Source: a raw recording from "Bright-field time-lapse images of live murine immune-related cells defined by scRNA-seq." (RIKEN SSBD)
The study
The depositors filmed single live mouse cells in bright field, then isolated each with an automated cell picker and profiled it by single-cell RNA sequencing, which gave its type. One set covers three cell lines (T cell, leukemia, hematopoietic progenitor); the other covers primary peripheral blood mononuclear cells (CD4+ T, CD8+ T and B cells).

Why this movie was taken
It is one of many in the blood-cell set, made to pair a cell's live appearance with its sequenced type, and was not chosen for any event. The target is a primary CD8+ T cell; any other cell in view is of unknown type. There is no label or reporter: grey levels are optical contrast and depend on focus. Nikon Ti2-E inverted microscope, 20x objective, one focal plane; 30 frames, 1 min apart, 0 to 29 min. The field is 32 x 32 µm, enlarged 4x (bicubic) to 0.08 µm per pixel from 0.32, so fine detail is limited. Contrast is fixed; no frames were dropped or averaged. The crop appears to be re-centred on the target in each frame (inferred), so its travel cannot be read, and neighbours or debris may shift because the crop moves. No treatment or control is recorded; medium, temperature and substrate are unknown.

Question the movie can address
What do the outline, size, internal texture and surroundings of this cell look like over 29 min, and do they change?

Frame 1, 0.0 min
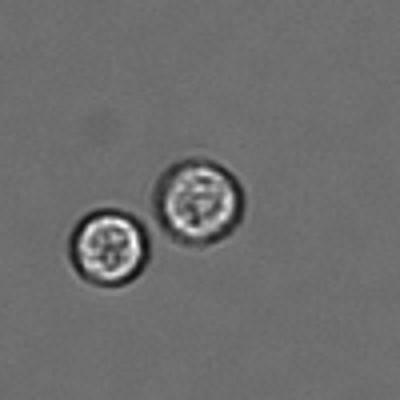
The CD8+ T cell at the centre is in a rounded, unpolarised state, as expected of a circulating lymphocyte that is not crawling. It is about 7 µm across with a nearly circular edge, and no lamellipodium, trailing uropod or bleb is visible. In resting T cells generally, the nucleus fills most of the volume, leaving a thin shell of cytoplasm under a contractile actin cortex and a membrane folded into microvilli. Chemokine, integrin ligand or antigen-receptor signals can break this symmetry within minutes, driving actin growth at one side and myosin contraction at the other.

The mottled interior probably reflects mainly clumped chromatin, perhaps with overlying organelles, but unlabelled contrast at this resolution cannot separate them. The smooth, unbroken outline suggests an intact cell, though it does not prove viability.

A slightly smaller round cell of unknown type, roughly 6.5 µm across, lies close by. A narrow gap separates the two outlines, so I see no flattened contact or synapse. Its crisper rim may only mean that it sits at a different height relative to focus.

With no recorded stimulus, the movie asks whether this cell stays quiescent in shape or spontaneously polarises, spreads, swells or engages its neighbour over 29 min.

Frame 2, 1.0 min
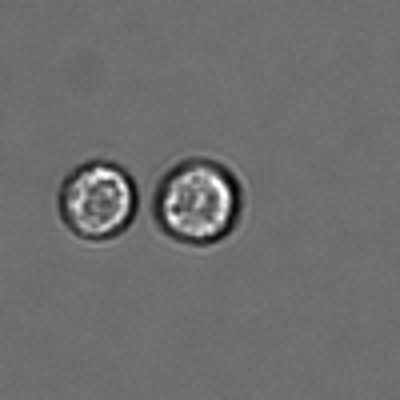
The CD8+ T cell and its neighbour shift relative to each other without making contact. The direction from one to the other swings by roughly 25 to 30 degrees, a relative displacement near 4 µm, while their centres stay about 8 µm apart. A faint background smudge shifts much as the neighbour does, so the target probably did most of the moving. Crawling T cells can cover this distance in a minute, but this cell shows no leading edge or uropod, so passive drift or rolling of a weakly attached cell is the simpler explanation.

The interiors of both cells are rearranged. In the T cell, a dark spot now lies nearer the side facing the neighbour; if it is the same structure, the cell has probably turned, though a focus change could contribute. The T cell's size is about the same, but its outline is slightly more angular. That could be mild cortical remodelling or a new viewing angle, and is not yet polarisation.

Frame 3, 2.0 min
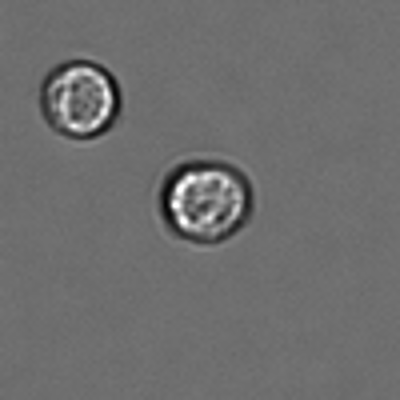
The CD8+ T cell and its neighbour separate, ending the close proximity without ever having visibly touched. Their centres are now about 13 µm apart instead of 8, leaving roughly 6 µm of clear medium, and no tether or membrane strand joins them. The relative displacement is about 8 µm in one minute, twice that of the previous interval. Naive T cells in lymph nodes can crawl this fast, but they do so with a polarised body, which this cell lacks. Drift or rolling with little adhesion remains more likely, although a brief polarised state between frames cannot be excluded.

The T cell is now slightly oval, about 7.2 by 6.5 µm, and its internal dark patches are rearranged, consistent with turning or mild cortical deformation. The neighbour stays round and keeps a pocket, probably cytoplasm beside an off-centre nucleus, on the same side, so it has probably turned less. The background smudge has left the field, which weakly supports the T cell as the main mover.

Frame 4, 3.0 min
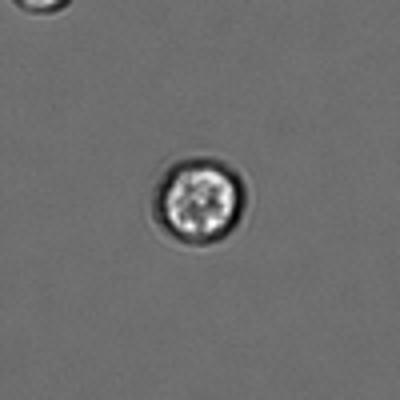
The CD8+ T cell returns to a nearly circular outline, about 7 µm across, so the oval shape one minute earlier was not a step toward stable polarity. A resting cortex under even tension would restore a sphere, but a slightly elongated cell turned end-on would look the same. Its internal patches are again rearranged and the interior looks brighter, which fits turning, perhaps with a small change in height or focus.

A faint shoulder, under about 1 µm, now lies on one flank. It could be a small bleb, a ruffle or an out-of-focus bulge. It sits roughly at right angles to the cell's motion, so it does not look like a leading edge or uropod.

The T cell has travelled away from a neighbour that hardly moved. Their centres are now roughly 22 µm apart, and over the three steps the neighbour has stayed within about 1 µm per minute of the faint background texture, while the T cell moved about 5, 8 and 10 µm past it in almost the same direction. Such straight steps by a rounded cell favour passive transport of a weakly attached cell, beside a neighbour that is probably better anchored.

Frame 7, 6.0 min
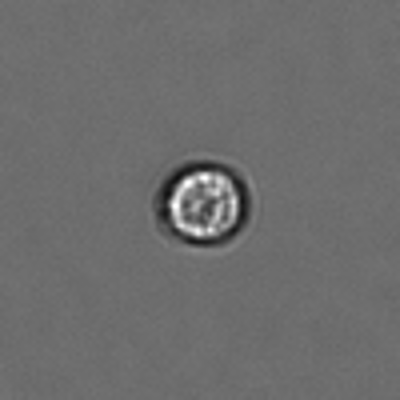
The CD8+ T cell keeps its rounded body but has an uneven, changing surface, so its cortex is probably not fully quiet. The faint shoulder of 3 min becomes a rough-edged protrusion about 1 µm long at 4 min, which makes an out-of-focus artefact less likely. At 5 min that flank is smooth and a small bump sits on nearly the opposite side; at 6 min a low shoulder is back where the first one was.

Local actin ruffling, or small blebs that form and are pulled back by myosin, could do this within a minute. One lasting protrusion carried around by a turning cell would look similar, and the reshuffled internal patches favour some turning. One-minute sampling cannot decide between them.

The protrusion does not grow into a stable front or uropod, and the body stays about 7 µm across, so there is no sustained polarisation or swelling. With the neighbour out of view, the faint background texture still shows the cell moving about 6 to 7 µm per minute, close to its earlier direction whichever flank carries the bump. That uncoupling of surface relief from direction fits a cell being carried rather than one crawling.

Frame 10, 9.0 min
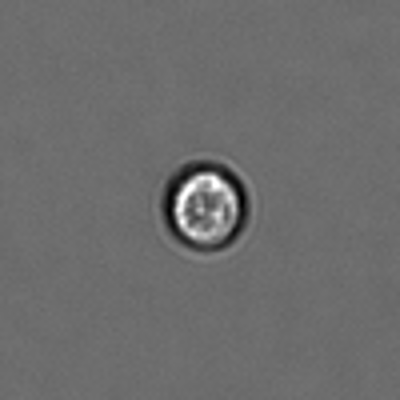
The CD8+ T cell still shows a small surface irregularity that changes place, and the body does not polarise. The low shoulder of 6 min gives way at 7 min to a rough, notched bump under 1 µm, roughly 45 to 60 degrees further round the edge. At 8 min that flank is smooth and a small notch or bump sits nearly opposite; at 9 min the whole visible edge is smooth.

Only one clear irregularity shows at a time, as expected if a turning cell carries one lasting protrusion in and out of profile. The internal patches, rearranged each minute, also suit turning. Brief blebs or ruffles at different sites remain possible, so my earlier inference of an active cortex is weaker than I put it.

The cell ends only very slightly oval, clearly less than at 2 min, and shows no spreading, swelling or stable front. Against the faint background texture it continues to travel about 5 to 8 µm per minute in much the same direction, again without a polarised body, so passive transport remains the better reading.

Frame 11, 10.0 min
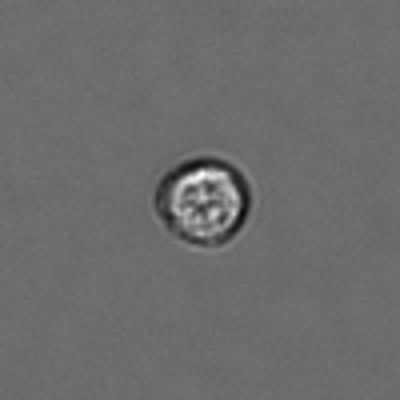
The CD8+ T cell now has a broad, low bulge on one flank, the widest surface change so far, though still not a polarised front. The bulge spans roughly 4 µm of the edge and stands out by about 0.5 to 1 µm, ending in a sharp notch. It lengthens the cell to about 7.7 by 7.2 µm without clear swelling of the main body.

Its grainy interior, set apart from the mottled body, suggests cytoplasm free of large organelles, as in a bleb where membrane lifts from the cortex, or an actin ruffle seen edge-on. Either could form within the minute since the edge looked smooth. The bulge could also have been above or below the cell and turned into profile, since the internal patches are rearranged again; a small focus change may add to this.

The edge beyond the notch is also uneven, so one small lasting protrusion, which I favoured at 9 min, explains this less well. Some cortical remodelling becomes more likely, perhaps with turning.

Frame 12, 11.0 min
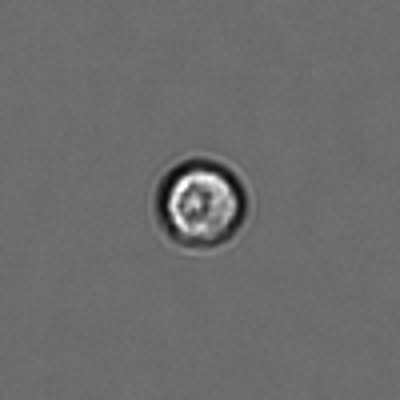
The CD8+ T cell has returned to a nearly circular outline about 7.3 µm across, so the broad bulge did not become a stable leading edge. If it was a bleb, actin and myosin could have rebuilt a cortex beneath the membrane and pulled it back; in other cells this takes about a minute. A collapsing ruffle, or a bulge turned out of profile, would look the same. A faint irregularity remains near the old notch, with a thinner, uneven rim beside it, which weakly favours retraction in place.

The internal patches are again rearranged, and a loose dark ring now lies off-centre, nearer the flank that carried the bulge. This may be chromatin or organelles seen from a new angle. The rim and halo are stronger all round, so a height or focus change probably contributes and could hide a shallow protrusion. The main body shows no clear swelling or spreading.

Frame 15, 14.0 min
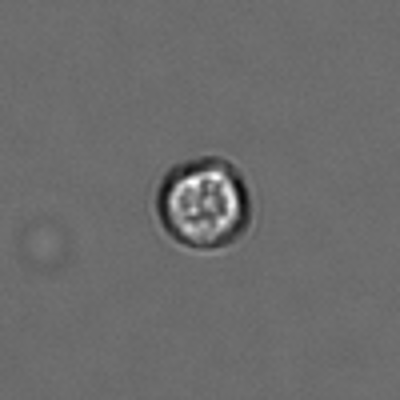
The CD8+ T cell keeps making or displaying small edge irregularities without building a leading front, so it remains unpolarised. A fine notch and bump, well under 1 µm, appear on one flank at 12 min and are reduced to a faint corner further round by 13 min. By 14 min a low shoulder about 3 µm wide and 0.5 µm high lies further still in the same direction.

Between 11 and 12 min the interior keeps its arrangement, a dark ring around a paler spot with a grainy, probably cytoplasmic, crescent beside it. The new notch beside that crescent is therefore more likely a local bleb or ruffle than old relief turned into view. The later shifts come with rearranged patches, so there a lasting protrusion carried round by turning is still possible, although the feature changes form and the crescent ends up roughly opposite it.

The cell keeps moving about 6 to 9 µm per minute past the faint background texture in its earlier direction, and a different out-of-focus smudge comes into view and shifts exactly with that texture. A cell rolling without slip would have turned about 100 degrees between 11 and 12 min, so in that minute it probably slid or floated. Its diameter stays near 7.3 µm, with no swelling or spreading.

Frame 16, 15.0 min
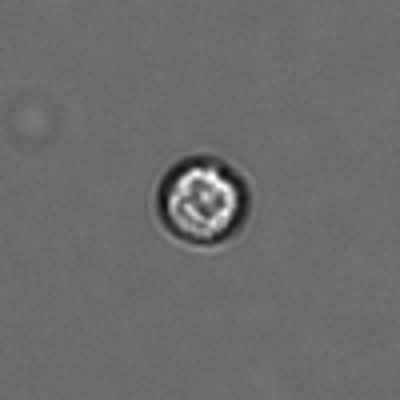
The CD8+ T cell loses the low shoulder it had a minute ago and is nearly circular again, about 7.3 µm across, so this irregularity was also short-lived in view and did not seed a leading front. A bleb or ruffle pulled back by the actin-myosin cortex would do this, as would a bulge turned out of profile. A slight flattening remains on the adjacent flank. The dark rim is broader and more even, so a height or focus change may hide shallow relief.

The interior is rearranged again: a bright streak about 2 µm long now lies between dark patches, with a greyer crescent beyond it. The crescent could be cytoplasm beside an off-centre nucleus, seen from a new angle, which would fit turning.

The cell moves about 10 µm past the faint smudge, more than in the previous minute. The smudge shifts exactly with the background texture, so it is a fixed mark rather than a floating particle, and the displacement belongs to the cell. Such travel by a rounded cell, in the direction it has held since the start, again favours passive transport over crawling.

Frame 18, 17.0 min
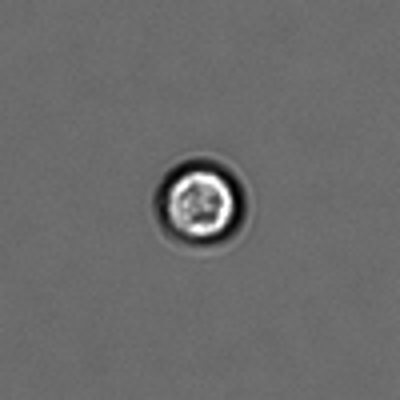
The CD8+ T cell remains a rounded, unpolarised lymphocyte, with only faint surface relief and no leading front or uropod. One flank is slightly uneven at 16 min, and at 17 min a low shoulder of no more than about 0.5 µm sits a little further round. It could be a small bleb or ruffle, or a lasting bump partly turned into profile.

The outer edge stays about 7.2 to 7.4 µm across, so the cell neither swells nor spreads. The mottled interior looks smaller by 17 min, but the dark rim and bright inner ring thicken together, so a height or focus change explains this better than nuclear condensation. The internal patches are rearranged at each step, still consistent with turning.

The cell moves about 9 µm between 15 and 16 min, before the fixed smudge leaves view, and about 7 µm in the next minute against the background texture. These steps continue in nearly the same direction without a polarised body, as expected of a weakly attached cell carried by fluid or settling along a slight slope.

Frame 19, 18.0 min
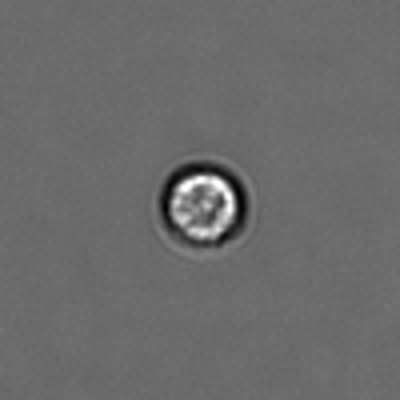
The CD8+ T cell shows a new surface irregularity well away from the last one, which favours separate short-lived blebs or ruffles over one protrusion carried round. The shoulder of 17 min is gone and that flank is smooth. A sharp notch beside a low bulge, about 0.5 µm high, now lies roughly 120 degrees round the edge, with a fainter unevenness between the two sites.

The interior is unusually well preserved: dark patches still lie in roughly the same three places around a paler centre, with no matching in-plane rotation. A membrane bulge held by the actin-myosin cortex could form or retract within this minute, though relief just outside the focal plane could also have tilted into view. The cell nevertheless moves about 6 µm past the background texture, and rolling without slip would have turned it by about 100 degrees, so it was probably sliding or floating in this minute.

The mottled interior looks slightly larger again as the bright inner ring thins, which supports a reversible height or focus change at 17 min and weighs against nuclear condensation. The body remains about 7.1 µm across, with no swelling, spreading or polarised front.

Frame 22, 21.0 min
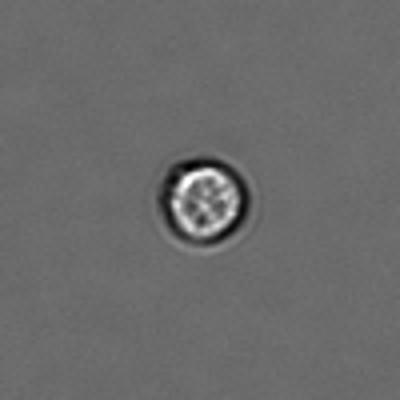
The CD8+ T cell shows another rough surface protrusion but still does not polarise, so its surface keeps changing without building a leading front. At 19 min the sharp notch of 18 min is gone, but a broad, low bulge of roughly 0.5 µm lies beside its site and lengthens the outline slightly; it is fading at 20 min. A slight corner then appears on nearly the opposite flank, and by 21 min that flank carries a notched, two-lobed bump, about 3 µm wide and 0.5 µm high.

Between 19 and 20 min the interior is largely preserved, with a pale spot and its dark surround in the same place and a separate dark patch beside them. The change of relief in that minute therefore looks more like local blebbing or ruffling than turning. The cell also moves about 11 µm past the background texture without the large turn that rolling would bring, so it probably slid or floated.

By 21 min the off-centre dark oval has given way to several discrete dark spots, so turning probably resumed and could have brought the two-lobed bump into profile. The spots could be heterochromatin clumps, which are prominent in mouse nuclei, but overlying organelles and a focus change are alternatives. The body shows no clear spreading or swelling.

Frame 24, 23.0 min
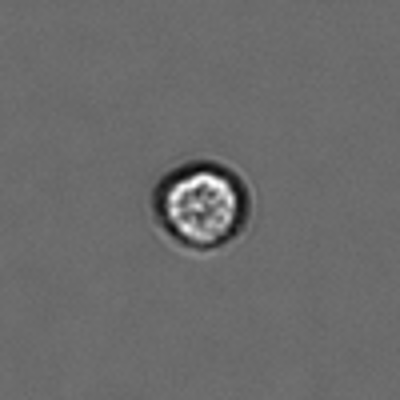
The CD8+ T cell loses one surface protrusion and soon shows a broader, lower bulge on much the same flank, still without forming a stable front. The two-lobed bump of 21 min is gone at 22 min, leaving that flank smooth while the opposite edge looks slightly angular. By 23 min the first flank extends as a blunt corner, making the cell about 7.7 by 7.2 µm.

Recurrence near one site could mean a locally weak or active patch of cortex, where blebs or ruffles form and are pulled back within a minute or so. However, the internal patches are rearranged in both steps, so turning may instead have moved the same relief out of profile and back.

The bright inner boundary is indented beside the bulge at 23 min. This could reflect cortical deformation or an uneven nuclear edge, but a thicker dark rim suggests that focus contributes. The modest lengthening is not clear evidence of swelling or spreading.

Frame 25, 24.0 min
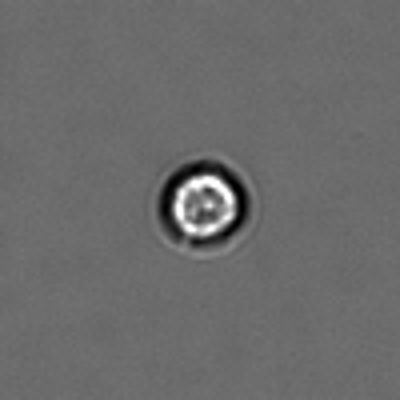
The CD8+ T cell loses the blunt bulge of 23 min and is nearly round again, about 7.4 by 7.1 µm, so the lengthening did not lead to a stable front. A bleb or ruffle pulled back by the actin-myosin cortex would fit, as would a bulge turned out of profile. A narrow notch now cuts the edge roughly 60 degrees further round, with a low, uneven stretch beside it. It could be a crease between two small membrane bulges, or the base of the same protrusion seen from a new angle.

The inner boundary has lost its indentation, which weakens the case for a lasting dent in the cortex or nucleus. The mottled interior looks smaller while the bright ring and dark rim thicken together, as at 17 min, so a height or focus change is likelier than nuclear condensation. Its patches, now on either side of a bright central spot, are again rearranged, consistent with turning. There is no swelling, spreading or polarisation.

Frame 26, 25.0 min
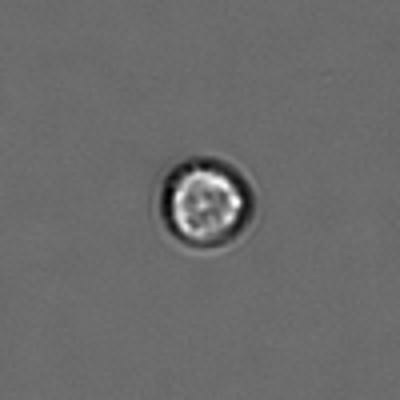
The CD8+ T cell smooths the notched flank of 24 min and still builds no front, so this irregularity, like the earlier ones, did not seed polarity. A crease between small blebs could be erased as the actin-myosin cortex pulls the membrane back, or simply turned out of profile. The rim is now finely broken at two or more points, roughly 100 to 140 degrees round the edge from the old notch. They could be tiny blebs or ruffles seen edge-on, but they barely change the outline and are too small to call new protrusions.

The mottled interior looks larger again as the bright ring thins, which supports a reversible focus or height change at 24 min rather than nuclear condensation. Several dark patches now surround a paler centre, probably chromatin clumps or organelles in a new view. A bright point about 0.5 µm across sits at a corner of the inner boundary; it could be a refractile granule, a membrane fold or a local lens effect. The body is about 7.5 by 7.4 µm, too small a difference to show swelling or spreading.

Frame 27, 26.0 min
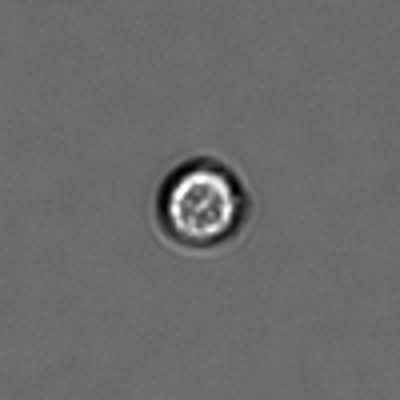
The CD8+ T cell now shows a small pointed protrusion, about 0.5 µm high and 2 µm wide, on the flank where the bright point sat at 25 min, and it still has no polarised front. The shared position suggests that the point was an early sign or out-of-profile view of this relief rather than an unrelated granule, though a chance match is possible. The dark rim is broken and greyer at its base, as thin cytoplasm in a small bleb or actin ruffle could look. It could have grown within the minute or tilted into profile.

The dark patches now lie around an oblique bright streak in the centre, so some turning remains likely. The mottled interior again looks smaller while the bright ring thickens, another reversal that fits focus or height rather than nuclear condensation. The outline, bump included, stays near 7.5 µm across, with no swelling or spreading.

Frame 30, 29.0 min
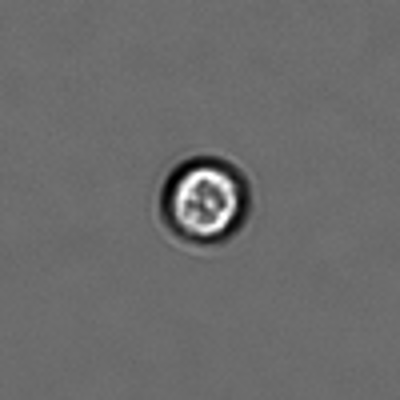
The CD8+ T cell ends the movie rounded and unpolarised, having lost its last clear protrusion. The pointed bump of 26 min is only a slight, greyer edge at 27 min and that flank is smooth by 28 min. This stepwise loss fits a small bleb or ruffle being pulled back by the actin-myosin cortex, though turning out of profile remains possible. A faint notch and uneven rim appear at 28 min, roughly 130 degrees round the edge from the old bump, and are nearly gone at 29 min.

The internal patches change from fine spots to a curved dark patch, then to a broken ring around a pale centre, so turning and focus still limit what can be said about chromatin or organelles.

The cell is still being carried at about 10 µm per minute past the background texture. Summed over 29 min it has gone roughly 220 µm in an almost straight line, which a rounded cell with no front is unlikely to do by crawling.

The cell finishes about 7.3 by 7.2 µm across, close to its starting size. Its surface relief comes and goes, but none of the sampled frames shows sustained polarity, spreading or clear swelling. That fits a resting lymphocyte, but shape alone cannot establish its activation state or viability.

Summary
This CD8+ T cell behaves like a weakly adherent resting lymphocyte that is carried along: cortical tension probably keeps it round, while small areas of its surface bulge and smooth again. At 0 min it lies beside a slightly smaller cell of unknown type. The pair separate by 3 min without visible contact, the neighbour almost still and the T cell moving away. Measured against the faint background texture, the T cell covers about 5–11 µm every minute and about 220 µm in 29 min, in an almost straight line. A fixed smudge in view at 13–16 min shows the same steps. With no front or uropod, this is better explained by passive transport than crawling.

Surface relief comes and goes: a rough protrusion at 4 min, a broad bulge at 10 min that is gone at 11 min, a low bulge at 19 min, a two-lobed bump at 21 min, a blunt corner at 23 min, and a pointed bump at 26 min that fades by 28 min. Small blebs or actin ruffles retracted by actin and myosin could produce this, although turning explains part of it. The internal patches, perhaps chromatin and organelles, rearrange in most steps. The cell ends round.

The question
The movie answers this partly. Outline and size are clear: the cell stays nearly round, mostly about 7.0–7.5 µm across, about 0.5 µm longer when a bulge is in profile (10, 19 and 23 min), with no sustained polarity, spreading or clear swelling; 0, 15 and 29 min show this. Part of the slight ovalness may be optical, since the neighbour is narrowed along much the same axis at 0 and 2 min. Small surface irregularities do change, as at 6 and 23 min, but their mechanism is unresolved.

Internal texture changes repeatedly, yet turning, height and focus prevent assigning this to the nucleus or organelles. Surroundings change from one close neighbour at 0 min to none in view from 4 min, because the T cell leaves it behind. Activation state and viability cannot be judged.

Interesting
1. The cortex may be locally active in an otherwise round cell. Relief appeared or changed at 11–12, 17–18 and 19–20 min while the internal patches stayed largely in place, which turning explains poorly. Confidence is moderate, since tilting could contribute. Fast three-dimensional imaging of membrane and F-actin would help. In T cells, partial Arp2/3 loss triggers blebbing (PMC7028084), so Arp2/3 inhibition should remove ruffles but not blebs, whereas blocking myosin should suppress blebs.

2. The cell is probably carried with little adhesion. Its net travel is 99% of its path, unlike the non-directional crawling of T cells at over 10 µm/min in lymph nodes (PMC4865483). In the same dataset, a CD8+ T cell and a round B cell from other plates moved in a similar direction at about 7–10 µm/min, while a polarising CD8+ cell from this plate wandered, ending about 20 µm from its start. Confidence is fairly high for passive movement and low for its cause, such as fluid flow, a sloping floor or, after the neighbour leaves, stage movement. During the three steps listed above the cell moved 6–11 µm without the turn of 100 degrees or more that rolling without slip requires, so it probably slid or floated at those times. Beads as flow tracers, on ICAM-1-coated and non-adhesive surfaces, would test this.

3. The mottled interior looks smaller at 17, 24, 26, 28 and 29 min as the bright ring thickens, and it had enlarged again at 18 and 25 min. The ring also strengthens overall from start to end, so slow focus or height drift is likely; real nuclear change is a low-confidence alternative. Z-stacks with a live DNA dye would decide.

